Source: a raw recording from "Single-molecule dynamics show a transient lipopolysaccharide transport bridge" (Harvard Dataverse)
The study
The authors image single dye-labelled subunits (LptA, B, C, D or E) of the machine that carries lipopolysaccharide (LPS) from the inner to the outer membrane of bacteria, inferred to be live Escherichia coli. Movies were collected for tracking or for spot lifetimes, under several perturbations with controls.

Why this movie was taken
It is one of several recordings of labelled LptB, the cytoplasmic ATPase of the inner-membrane complex, in cells carrying arabinose-inducible extra wild-type LptC. This is the uninduced control (no arabinose), for comparison with induced cells. Yellow to white: LptB by TIRF, which lights only the side of each cell next to the coverslip; tag and dye unknown. Blue: cell bodies from one inverted phase-contrast still taken about 19 s earlier, repeated in every frame and possibly offset. No stimulus during filming. First 150 of 500 frames, 0.10 s apart, 0 to 15.2 s; 30.7 µm crop chosen for spots, 0.080 µm per pixel. Smoothed, background subtracted, fixed contrast; no bleach or drift correction. Spots can vanish by bleaching, blinking or leaving the lit zone; some may be dye on the glass.

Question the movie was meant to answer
Without induction of extra LptC, how do individual LptB spots behave over time, and how much do they move?

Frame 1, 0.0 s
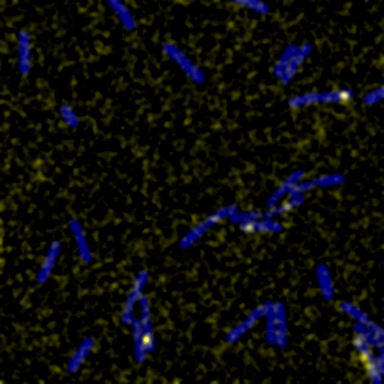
The Lpt machine carries LPS from the inner membrane, where it is finished, to the outer surface of these *E. coli* cells. From other work, two LptB ATPases sit on the cytoplasmic face of LptF and LptG, and ATP binding and hydrolysis drive LPS extraction. LPS then passes through LptC onto a periplasmic bridge of LptA, which ends at LptD/E in the outer membrane. A bridged complex should be held nearly still: in another *E. coli* system, linking an inner-membrane protein to outer-membrane proteins gave it their restricted mobility (PMC5852019). An unbridged LptB2FG(C) complex should diffuse within the inner membrane. Motion of LptB can therefore hint at whether its complex is engaged. Extra LptC could shift that balance, and these uninduced cells give the baseline.

At the start, few LptB molecules stand out: a compact spot near one pole of an isolated rod, another in a small cell group, and dimmer ones in the central cluster. Most rods show nothing above the speckle that also covers bare glass, probably because labelling is sparse and only the coverslip-facing membrane is lit. The two in the close-up carry weak, spread signal averaging about twice the glass level, probably several dim or moving LptB. The elongated signal along one crowded group probably combines several molecules, or dye on the glass. One frame cannot separate bridged from diffusing complexes.

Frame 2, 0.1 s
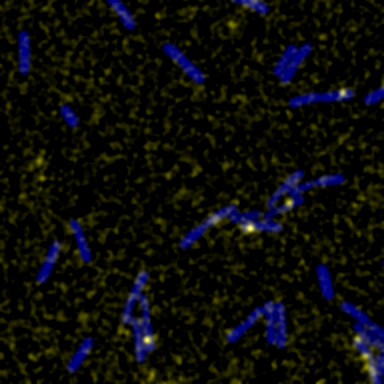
The LptB molecules that stood out at the start are still there one frame later, each within a few tenths of a micron of where it was. The spots in the small cell group and on the lower rod of the central cluster have barely moved. The one near the isolated rod's pole and the one in the upper part of the cluster shift by roughly 0.2 to 0.3 µm, which could be real motion or localization error for such faint spots.

This interval is too short to decide their state. A membrane complex diffusing at about 0.1 µm²/s, a plausible value for a multi-pass inner-membrane protein, would typically travel only about 0.2 µm in 0.1 s, so an unbridged complex could look almost as still as a bridged one. The cluster spots brighten while the polar one dims, but that is within frame-to-frame flicker and says nothing about assembly or loss of LptB.

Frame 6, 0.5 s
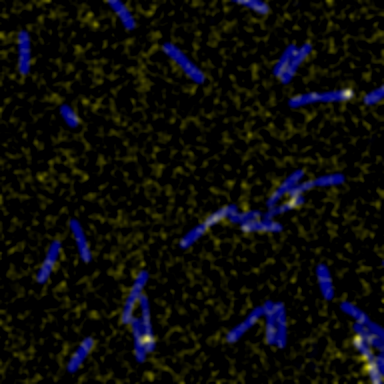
The LptB molecules are starting to behave differently from one another. In the small cell group, one stays within about 0.1 µm through every frame, whereas a complex diffusing at 0.1 µm²/s would typically travel about 0.4 µm in 0.4 s. That suggests tethering, possibly through a bridge to LptD/E, although dye stuck to the glass would look the same. The LptB near the isolated rod's pole ends about 0.4 µm closer to the tip, with much of that in the last frame, so it may be an unbridged complex drifting in the inner membrane, but one such step is weak evidence.

In the central cluster, the lower LptB fades over several frames while creeping about 0.3 µm toward the end of its rod nearest the bent rod. Slow membrane motion would do this, but so would two close emitters fading unequally. Dye loss, blinking or slight movement out of the lit zone could explain the fade; it need not mean LptB left its complex. The upper LptB nearly disappears at 0.2 s, returns close by, then shifts about 0.4 µm along its rod by 0.5 s, so it probably moves in the membrane as well as blinking.

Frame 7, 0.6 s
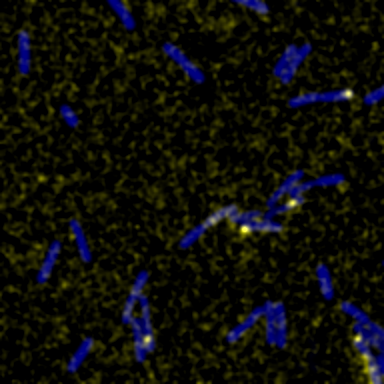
The lower LptB spot in the central cluster returns abruptly. After fading to barely above background at 0.5 s, it is the brightest spot in the field one frame later. It lies within about 0.2 µm of its last faint place but about 0.4 µm from where it shone at 0.1 s, further along the same creep toward the rod's end. Permanent bleaching of a single dye is therefore an unlikely explanation for the earlier fade. Either a dye left a dark state on a moving complex, or a second emitter near the rod's end switched on. A second labelled LptB diffusing in, or a cytoplasmic LptB joining LptFG there, would look the same, so this is not evidence of assembly.

The polar LptB in the isolated rod shifts only about 0.1 µm, so its earlier step toward the tip does not continue. This weakens the case for drift, although a pole also confines a freely diffusing complex. The LptB in the small cell group and the upper one in the central cluster also stay within about 0.1 µm, still compatible with tethering or dye on glass.

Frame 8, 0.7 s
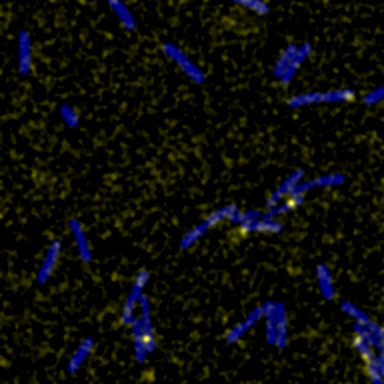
Most bright LptB molecules hold their places, but the lower one in the central cluster does not. It loses much of its sudden brightness and slips another 0.15 µm or so, ending about 0.5 µm from where it shone at the start and at the cell's edge. Its dark and bright spells therefore do not recur at one site. Free diffusion at 0.1 µm²/s predicts roughly 0.5 µm over 0.7 s, so a mobile complex fits, as does a hand-over between two emitters. Dye on the glass remains possible for the edge position.

The LptB in the small cell group and the upper one in the cluster move no more than about 0.1 µm while staying bright. For the former, 0.7 s of near-stillness compares with the same 0.5 µm expectation, so tethering gains some support. The polar LptB dims and shifts about 0.2 µm near the tip, within what confined diffusion or localization error could give. None of this flicker reports ATP hydrolysis or LPS transport.

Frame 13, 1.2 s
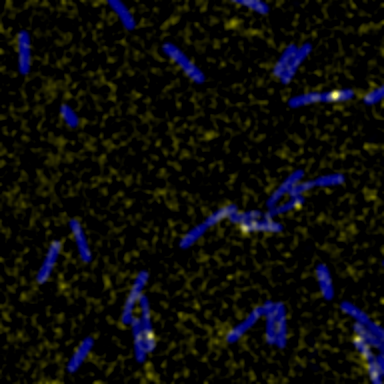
LptB mobility now separates more clearly. In the isolated rod, the polar LptB almost vanishes at 0.8 and 0.9 s, then a bright LptB lies about 0.7 µm further inward. The dark gap allows a second LptB to have taken its place. From 1.0 s, however, this LptB shines in every frame and moves another 0.4 µm inward by 1.2 s, against about 0.3 µm expected at 0.1 µm²/s. That stretch needs no replacement, so this complex probably diffuses in the inner membrane, unbridged. The inward move reverses the earlier step, so there is no directed drift.

The upper LptB in the central cluster creeps about 0.5 µm along its rod, which argues against a tight tether or stuck dye. The one in the small cell group goes dark at 0.9 s and returns 0.3 to 0.4 µm away, so my earlier support for tethering there is weakened. The lower cluster LptB steps back about 0.3 µm at 0.8 s, then stays within about 0.1 µm, showing that stage drift did not cause these moves; it may now be held, or be dye on glass.

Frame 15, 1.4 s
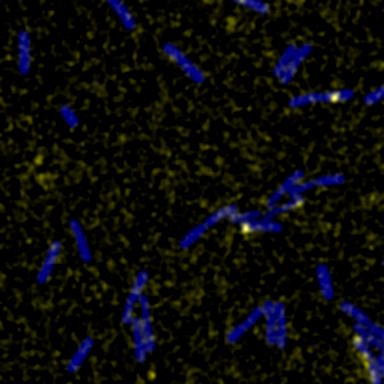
The LptB in the isolated rod stops travelling after its large move: it jitters by 0.2 to 0.3 µm and ends within about 0.2 µm of its 1.2 s position. Diffusion at 0.1 µm²/s predicts roughly 0.3 µm in 0.2 s, so a free complex could do this by chance. A mobile complex may have paused, or a second, slower LptB may have replaced the polar one, an alternative already left open.

In the central cluster, the lower LptB brightens but stays within about 0.1 µm, still consistent with a held complex or dye on glass. The upper one shifts about 0.2 µm and dims, adding little to its earlier creep.

The LptB in the small cell group disappears by 1.3 s and is still absent at 1.4 s. Because it went dark and returned before, this could be another dark spell, bleaching or exit from the lit zone; it does not show release from LptFG.

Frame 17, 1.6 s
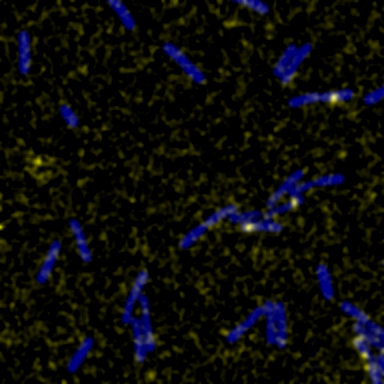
The LptB molecules that remain visible all move modestly over this interval. In the isolated rod, LptB dims at 1.5 s, shifts by about 0.3 µm, then recovers within 0.1 µm of its 1.4 s place. It lies about 0.25 µm from where it was at 1.2 s, against roughly 0.4 µm expected at 0.1 µm²/s. If this is the molecule that travelled earlier, it may have slowed, perhaps by joining a bridge, but ordinary diffusion over so short a time gives such a result often.

In the central cluster, the lower LptB moves about 0.3 µm inward along its rod in two similar steps, back to where it shone at the start. If one molecule made the whole excursion, that weakens the case for dye on glass or a rigid tether; two neighbouring emitters would also explain it. The upper LptB shifts by 0.3 to 0.4 µm and brightens, consistent with membrane motion.

The neighbouring bent rod carries spread LptB signal that brightens near its bend at 1.5 s without forming a compact spot. It exceeds the glass level in each frame of this interval, so it is probably several dim or moving molecules rather than one brief arrival. The LptB lost from the small cell group has not clearly returned.

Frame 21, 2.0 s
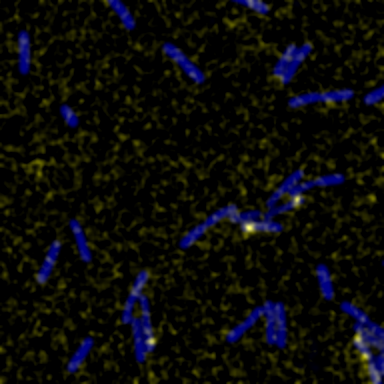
The LptB molecules visible now mostly hold still, and the main changes are in whether their dyes shine. The lower LptB in the central cluster brightens and stays within about 0.1 µm through every frame, against roughly 0.4 µm expected of free diffusion at 0.1 µm²/s. Its previous inward shift therefore did not begin a run, so a held complex, perhaps bridged to LptD/E, again fits well, though dye on glass is not excluded.

In the isolated rod, LptB moves only about 0.25 µm through 1.9 s, then vanishes in one frame. Without a gradual fade or large prior move, this favours bleaching or blinking; a quick exit from the lit zone is also possible, and LptB need not have left LptFG.

The upper cluster LptB flares at 1.7 s, nearly disappears, and returns at 2.0 s about 0.2 µm away, consistent with blinking. In the small, A-shaped cell group that lost its LptB at 1.3 s, LptB shines again near the cell edge, clear at 1.9 and 2.0 s about 0.4 µm from its 1.2 s place. It may be a returning dye or a new arrival.

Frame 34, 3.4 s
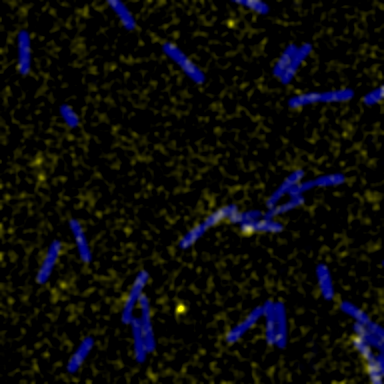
The population of shining LptB shrinks over this interval while its mobility hardly changes. In the isolated rod, the LptB that went dark at 2.0 s shines again at 2.1 and 2.2 s within about 0.3 µm of its last bright place, then is lost. Its one-frame disappearance was therefore probably blinking, not bleaching. In the central cluster, the lower LptB stays bright through 2.7 s, is faint or dark from 3.0 to 3.2 s, then returns dimly by 3.4 s within about 0.2 µm, consistent with blinking near one place. The upper LptB stays within 0.2 to 0.3 µm until 2.7 s, against about 0.5 µm expected of free diffusion at 0.1 µm²/s, then is gone from 3.0 s. LptB in the A-shaped group fades and is lost by 2.5 s. Bleaching, blinking or exit from the lit zone could each explain these losses, so they do not time LptB's release from LptFG.

At 3.4 s the brightest spot in the field appears abruptly on bare glass, over 2 µm from any cell. It is probably stray dye or labelled debris landing or switching on, and weaker signals recur on glass elsewhere. Off-cell dye can thus outshine LptB in cells, so stillness alone remains weak evidence for a bridge.

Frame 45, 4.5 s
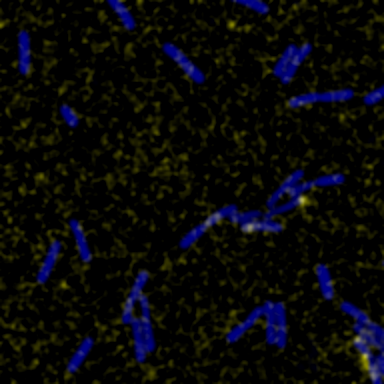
Individual LptB molecules again switch between visible and dark while staying in the same short stretch of membrane. In the central cluster, the lower LptB is dark or very faint from 3.6 to 3.9 s, then returns within about 0.2 µm. The upper LptB, lost at 3.0 s, has probably come back: LptB shines near the same rod tip, on the far side of the cluster, from 3.7 to 4.0 s. It shifts about 0.4 µm there without a gap, is lost, and is back by 4.5 s about 0.3 µm from its 3.9 s place; free diffusion at 0.1 µm²/s predicts roughly 0.5 µm over that gap. Slow or confined diffusion fits better than a rigid bridge, though a second molecule could have replaced it.

In the crowded group, LptB signal shines at two sites about 1.5 µm apart, usually in the same frames, with their relative brightness changing. They are therefore separate emitters, not one complex shuttling.

The bright off-cell spot lasts only one frame, while fainter off-cell signals about 4 µm from cells flicker in place. Blinking at a fixed site is therefore not specific to bridged LptB.

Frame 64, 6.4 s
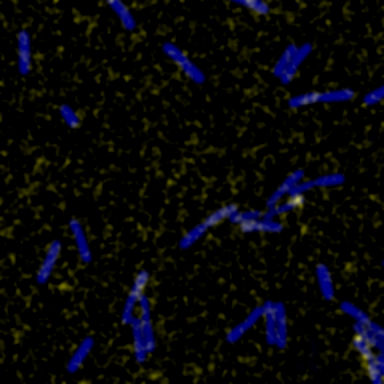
The off-cell dye now gives an internal measure of how still an immobile emitter looks. A spot on bare glass, about 4 µm from the nearest cell, flickers from 4.8 to 6.1 s within about 0.15 µm and is lost by 6.4 s. LptB shifts of 0.1 to 0.2 µm therefore need be no more than localization error.

Against that, the LptB near the rod tip on the far side of the cluster shifts about 0.3 µm between 4.5 and 4.8 s without a gap, then is dark until about 6.1 s. By 6.4 s it shines again about 0.2 µm from its 4.8 s place and about 0.4 µm from its 4.5 s one. The shift before the gap exceeds the glass spot's jitter, yet the total falls short of the roughly 0.9 µm expected at 0.1 µm²/s since 4.5 s. Slow or confined membrane diffusion fits better than rigid tethering or free movement, unless a second LptB replaced it.

LptB flares at the bend of the bent rod at 4.8 s, and weaker, more spread signal there afterward could be the same molecule moving or several dim ones. The lower cluster LptB keeps flickering near its site.

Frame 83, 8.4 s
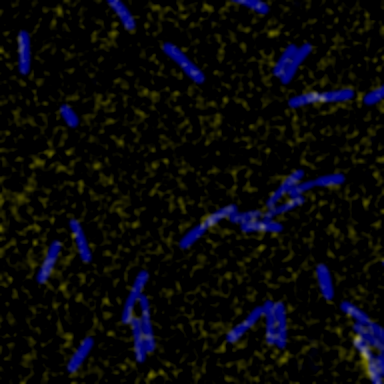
The LptB near the rod tip on the far side of the central cluster now looks mobile rather than rigidly held. It moves back and forth by 0.2 to 0.3 µm per frame from 6.4 to 6.9 s, fades at 7.0 s and is dark through 7.3 s. At 7.4 s it shines again within about 0.1 µm of where it was at 6.9 s, so the same molecule probably blinked. It then travels about 0.5 µm along the rod by 7.8 s without a gap, and is dim again by 8.1 s. From 6.7 to 7.8 s, a flickering dye on glass, about 4 µm from any cell, stays within about 0.1 µm, so neither stage drift nor localization error explains the shift.

Free diffusion at 0.1 µm²/s predicts roughly 0.4 µm for the last 0.4 s and 0.65 µm for the whole 1.1 s, close to what LptB covers. The complex could be unbridged, or briefly confined and then freed; because the run is continuous, replacement by a second LptB is not needed to explain it.

In the crowded group, both bright sites still shine together, as expected of separate emitters. By 8.4 s little stands out elsewhere, through bleaching, blinking or exit from the lit zone.

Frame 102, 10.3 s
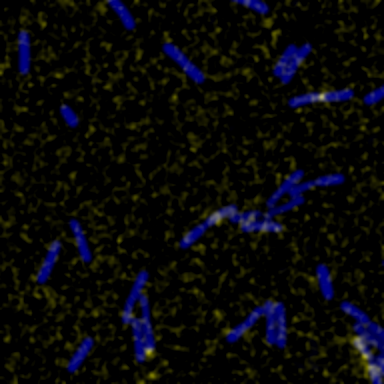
The surviving LptB signal comes mostly as brief returns, so this interval adds more to the picture of blinking and bleaching than to any track. In the isolated rod followed from the start, LptB is faint at 8.4 s, flashes near midcell at 8.5 s, then returns at 9.8 s and again from 10.1 s. It ends at 10.3 s about 0.2 to 0.4 µm from the earlier flashes. Free diffusion at 0.1 µm²/s predicts roughly 0.9 µm in 1.9 s, so a slow or confined complex fits, but so does a second LptB. One midcell spot does not imply recruitment to a division site.

In the bent rod of the central cluster, spread LptB signal persists along the half beside the bend, its brightest point changing by a micron or so between frames. That is either fast membrane diffusion blurring the signal or, more probably, several dim molecules.

The spot at a lower pole of the A-shaped group appears only at 10.3 s. Off-cell dye less than 2 µm away flickers at a fixed site, so this could also be dye on glass.

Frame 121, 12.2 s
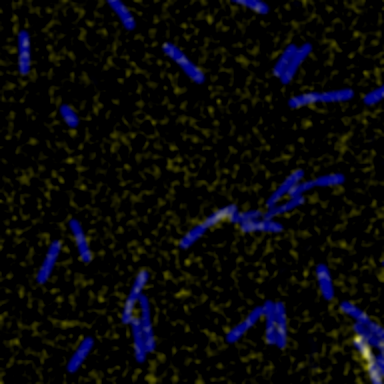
LptB adds one short, bright burst and one steady site over this interval. At the lower pole of the A-shaped group, the LptB first seen at 10.3 s becomes the brightest in the field at 10.6 s. It moves inward by about 0.5 µm in all before it dims at 10.7 s and is gone by 10.8 s. Free diffusion at 0.1 µm²/s predicts roughly 0.4 µm in 0.4 s, so a mobile complex fits and stuck dye fits less well. The sudden loss could be bleaching, blinking or exit from the lit zone around the cell's edge; it does not report LptB leaving LptFG.

In the crowded group, a compact emitter at 10.9 s is at nearly the same place at 11.6 and 11.9 s, within about 0.1 to 0.2 µm, against roughly 0.6 µm expected of free diffusion at 0.1 µm²/s over 1 s. That fits a bridged complex, but immobile dye looks just as still, and the signal is elongated again by 12.2 s.

Spread signal persists near the bend of the bent rod, probably from several dim LptB. The midcell LptB in the isolated rod fades by 10.5 s, so its brief appearance gives no track.

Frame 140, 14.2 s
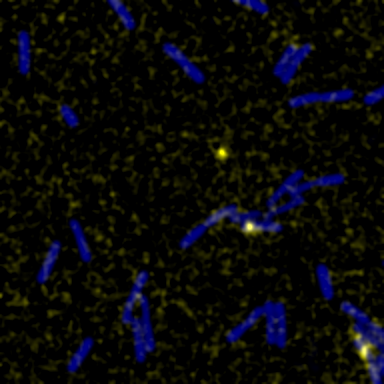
LptB shines strongly again on the lower rod of the central cluster, at what appears to be the site followed from the start. Faint signal there at 12.5 and 12.9 s becomes a compact bright spot by 13.3 s and stays within about 0.25 µm through 14.2 s, settling and brightening further from 13.9 s. Free diffusion at 0.1 µm²/s predicts roughly 0.6 µm in 0.9 s, so a held complex, possibly bridged to LptD/E, fits better. The return could be a dye leaving a dark state, the same complex re-entering the lit zone, or a second LptB captured there; it does not show complex assembly.

Off-cell dye again limits that reading. An emitter over 4 µm from any cell appears at 13.9 s, is bright by the next frame and stays within about 0.1 µm through 14.2 s, so sudden brightness and stillness need no Lpt machine.

In the crowded group, the brightest signal alternates over roughly 0.4 µm, and at 13.7 and 13.8 s two close spots are resolved there. Several LptB molecules, or dyes, are therefore packed into that site.

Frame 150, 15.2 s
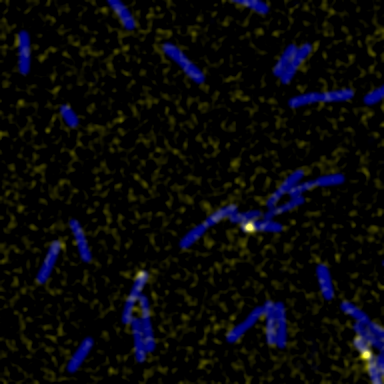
The LptB signal on the lower rod of the central cluster now gives the clearest evidence in the movie for a held complex. It shines in every frame and stays within about 0.1 µm for 1.0 s, against roughly 0.6 µm expected of free diffusion at 0.1 µm²/s. With no dark gap here, a succession of molecules is unlikely. It is, however, at least one and a half times as bright as in the first 3 s. Two dyes may shine together, perhaps the two LptB of one LptB2FG, or two complexes, or one dye closer to the glass. A bridged complex fits well, but the off-cell emitter, dark by 14.4 s, was equally still over its few frames and nearly as bright.

LptB at the apex pole of the A-shaped group looks looser. Its signal is spread at 14.4 s, compact about 0.4 µm closer to the tip at 14.7 s, faint, then back near the tip at 15.2 s. Pole-confined diffusion or several blinking molecules could explain this. The crowded group's main site stays lit throughout, while its neighbours flicker.

Without induced LptC, these 15 s suggest a mixture of nearly immobile and slowly mobile LptB, but blinking and stray dye prevent estimating the bridged fraction by eye.

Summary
From other work, LptB hydrolyses ATP beneath LptF and LptG, extracting LPS and passing it through LptC onto an LptA bridge to LptD/E. A bridged complex should be nearly still; an unbridged one should diffuse in the inner membrane. Few compact LptB spots shone at once, about four per frame early and two late, over weaker spread signal in the bent rod. In the isolated rod, LptB stayed near one pole until 0.7 s, lay 0.7 µm inward at 1.0 s after a dark gap, moved another 0.7 µm by 1.9 s without a gap, blinked, and was lost after 2.2 s. In the A-shaped group, LptB was still until 0.8 s, then reappeared displaced. On the lower rod of the central cluster, LptB wandered by about 0.5 µm in the first second, settled, went dark repeatedly from 3.0 s, and shone steadily again from 13.3 to 15.2 s. Near the rod tip across that cluster, LptB kept moving and blinking from 0.0 to about 8 s. The crowded group's main site was lit almost throughout. None of this reports ATP hydrolysis or LPS transport directly.

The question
Partly. Without induced LptC, LptB appears to include nearly immobile and slowly mobile molecules, often interrupted by dark spells. The stillest are the A-shaped group's LptB (0.0 to 0.8 s) and the lower cluster rod's (14.2 to 15.2 s), each within about 0.1 µm, no different from dye on bare glass (4.8 to 6.1 s). The best moving examples need no dark gap: the isolated rod (0.7 µm from 1.0 to 1.9 s) and the far cluster rod (about 0.5 µm from 7.4 to 7.8 s). The isolated rod's LptB covers about 0.45 µm in 0.5 s, or roughly 0.1 µm²/s, close to the 0.13 µm²/s reported for TatA-GFP in the *E. coli* inner membrane (PMC4276291). Others wander 0.3 to 0.5 µm without going further. That need not mean a bridge, because TonB, also anchored in the inner membrane, is confined to about 0.27 µm in radius without ligand (PMC5147803). The bridged fraction and true lifetimes cannot be judged by eye. One induced and one further uninduced recording, measured alike, gave overlapping displacements (about 0.2 to 0.3 µm in 0.5 s) from few tracks, so no effect of extra LptC can be claimed.

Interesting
1. The lower cluster rod has a recurrent LptB site: 0.0, 2.0 and 15.2 s agree within about 0.1 µm. Between, LptB crept about 0.5 µm to the cell's edge by 0.7 s and returned by 1.6 s, and the final signal is at least one and a half times as bright. A lasting bridge with an excursion, two complexes, or dye at the edge could explain this. Confidence is low to moderate. Test it with two-colour LptB and LptD imaging and an unlabelled-strain dye control.

2. LptB in the isolated rod may slow after 1.2 s, perhaps on joining a bridge, but a single free molecule could do this by chance: its displacements over 0.5 s are alike before 0.7 s and after 1.0 s. Confidence in a switch is very low. Test it with brighter dyes, state-switching analysis of many tracks, and LptA depletion, which should reduce slow states.

3. The crowded group shows LptB signal at sites about 1 to 1.5 µm apart. One is lit in nearly every frame for 15 s and two are usually lit together, whereas spots elsewhere go dark within a few seconds. Many complexes may collect there, or dye may be trapped between cells. Separate emitters are nearly certain; clustering is a guess. Test it with bleaching-step counts and site mapping in isolated cells.

